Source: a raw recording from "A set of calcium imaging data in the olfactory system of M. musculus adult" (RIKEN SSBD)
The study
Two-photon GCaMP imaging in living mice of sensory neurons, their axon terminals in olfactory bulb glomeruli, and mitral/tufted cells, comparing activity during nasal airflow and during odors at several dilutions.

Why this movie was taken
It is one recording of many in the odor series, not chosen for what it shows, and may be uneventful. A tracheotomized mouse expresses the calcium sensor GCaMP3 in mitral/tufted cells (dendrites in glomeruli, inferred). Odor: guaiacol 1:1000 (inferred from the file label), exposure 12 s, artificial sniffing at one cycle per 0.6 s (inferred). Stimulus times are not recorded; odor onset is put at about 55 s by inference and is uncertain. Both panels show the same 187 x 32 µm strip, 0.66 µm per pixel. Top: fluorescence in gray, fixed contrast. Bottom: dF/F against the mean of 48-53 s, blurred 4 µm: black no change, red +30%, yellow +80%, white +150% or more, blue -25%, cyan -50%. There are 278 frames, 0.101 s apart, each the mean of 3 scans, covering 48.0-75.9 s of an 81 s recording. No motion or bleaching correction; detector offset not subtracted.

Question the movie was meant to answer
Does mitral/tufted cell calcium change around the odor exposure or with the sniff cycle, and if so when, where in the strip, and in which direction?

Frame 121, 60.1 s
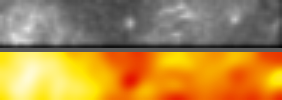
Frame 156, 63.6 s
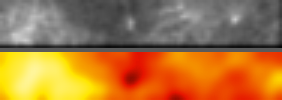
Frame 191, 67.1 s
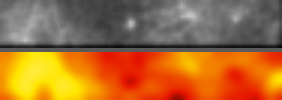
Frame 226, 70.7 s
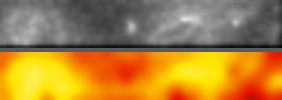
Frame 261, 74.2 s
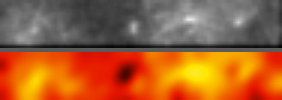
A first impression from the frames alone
The glomerulus recruited last over the odor pulses earlier within each sniff. The near-end zone takes more than three seconds to reach plateau, yet its ripples peak about 0.16 s before those of the first zone (notes' measurement; equivalently 0.44 s after). In common latency-coding schemes, stronger or higher-affinity input should come both sooner over the odor and earlier in the sniff, so the two orders disagree here. One reading (inference) is that the near-end ripple is mainly a periodic dip, such as inhibition or sensory block at odor arrival, on tonic drive, rather than an excitatory burst. Another is a true lag of 0.44 s. Opposed phases also argue against flicker or movement as a common cause.

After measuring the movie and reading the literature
Late-recruited glomerulus pulses out of step with its neighbour
In four recordings of the same spot in a mouse smelling guaiacol, one glomerulus-like zone took about three seconds longer than its neighbour to light up, yet its small sniff-by-sniff pulses peaked about a quarter of a sniff before the neighbour's; the cause is untested.

What cannot be tested comes first. There is no airflow trace, change of sniff rate, image of sensory input or block of inhibition, so the cause stays open. The sample is one pair of glomerulus-like zones, in four trials of one field.

Within that sample the observation is solid. Odor lights the mid zone within 0.2 s, while the near-end zone needs 2.9-3.1 s, in 4 of 4 trials. Yet near's sniff-locked ripple leads mid's by about 0.15 s, a quarter cycle: 16 of 16 three-cycle windows during odor and 15 of 15 afterwards. Before odor the relation is reversed, with near lagging in 13 of 13 windows. Phase then passes near antiphase, where lead and lag cannot be told apart, and settles at a lead as mid adapts.

The processing is unlikely to have produced this. The movie averages three scans per frame, about six frames per sniff, for both zones alike. Registration, undoing the gamma and an unclipped mid reference leave the phase unchanged. Only scattered mid light is shared, and subtracting it widens the lead. A synthetic trace with the real ramp, 7% scattered light and the pre-odor ripple gives a lag of 0.05 s instead. The clip covers 28 of 81 s, so full recovery is not seen.

My reading, at about 0.45, is slow tonic excitation trimmed on each sniff after other glomeruli respond. 'Peaking early' is then recovery between cuts, so the two orders need not disagree. Near lacks mid's fast-rise shape in 4 of 4. Between 3.5 and 14 s its ripple is larger when its mean is lower, the opposite of mid, and its mean rebounds 11-19% near the expected odor end, in 4 of 4.

Several measurements go against this. The inverse relation fails after 14 s and over the whole period. The dark gap shows it too, with a 7-11% rebound, perhaps through near's scattered light. An upright, advanced copy of mid fits as well as an inverted, delayed one. No sharp dip is visible. Suppression or slow dynamics already in the input, or a real 0.44 s delay, remain open.

The nearest paper opened is PMC8059884, with slow, tonic and inhalation-suppressed glutamate input. PMC6597857 and PMC12236928 describe phasic suppression and suppression of later channels. What is left is the comparison of recruitment order with sniff phase in one pair. The likely source could not be read, and overlap is plausible. This is real and repeatable, but probably a new case of a known kind.

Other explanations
(a) Suppressed or slow dynamics already in sensory or glutamate input, including partial sensory block: about 0.27. For: PMC8059884 finds facilitating, tonic and suppressive glutamate input matching M/T calcium. Against: no direct evidence here; not separable without imaging input.
(b) True excitatory bursts delayed about 0.44 s: about 0.18. For: identical phase modulo 0.6 s; glutamate time-to-peak spans 0.37-0.94 s in PMC8059884. Against: symmetric waveform and the ripple-mean relation at 3.5-14 s, itself not sustained later. One slow low-pass stage can only add up to 0.15 s lag, so smearing alone fails (inference).
(c) True excitatory bursts earlier in the sniff: about 0.05. Slow recruitment makes this unlikely but no measurement excludes it.
(d) Scattered light, movement, flicker, clipping or blood: about 0.05. Ramp, bleed and pre-type ripple simulated together do not reproduce it; registration does not change it. Blood is not measured directly.

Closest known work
Nearest: PMC8059884 (opened, passages read): glutamate input to M/T cells over repeated inhalations. Same: glomeruli differ in latency, some build slowly or tonically, and inhalation can cause phasic decreases. Differs: glutamate; recruitment order over seconds is not compared with sniff phase in the passages I saw. That comparison, in one pair of zones, is what is left.
PMC6597857 (opened, passages read): inhalation-linked M/T calcium with artificial inhalation. Same: phasic suppression whose detection depends on baseline activity. Differs: inhalation-triggered averages; no such pair seen.
PMC12236928 (opened, passages read): M/T cells of later glomeruli are suppressed by earlier ones. Same: late channels suppressed. Differs: order within one sniff, individual daughter cells.
PMC7378796 (opened, passages read): mitral and tufted cells lock to different sniff phases; cites Iwata 2017. Differs: ongoing sniff locking, no recruitment order.
PMC8578712 (opened, passages read): multisynaptic circuits shape slow patterns and suppression. Differs: pharmacology.
PMC3610170 (opened, passages read): glomerular M/T time courses; no matching result in passages seen.
PMC6367436 and PMC11908152: search results only, not opened.

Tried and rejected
Movement (registration leaves phase unchanged). Clipping (mid edge without clipping, same phase). Display gamma (no effect). Bleed (subtraction widens lead). Ramp, bleed and pre-type ripple simulated (gives -0.05 s). Waveform shape: against the fast-rise burst shape, not proof of a dip. Sign-flipped mid template: both signs fit equally. Inverse mean-ripple relation: holds 3.5-14 s only, fails later, and shared by the gap. Sensory block literature search not run: limit reached. Absolute inhalation phase: no airflow trace.

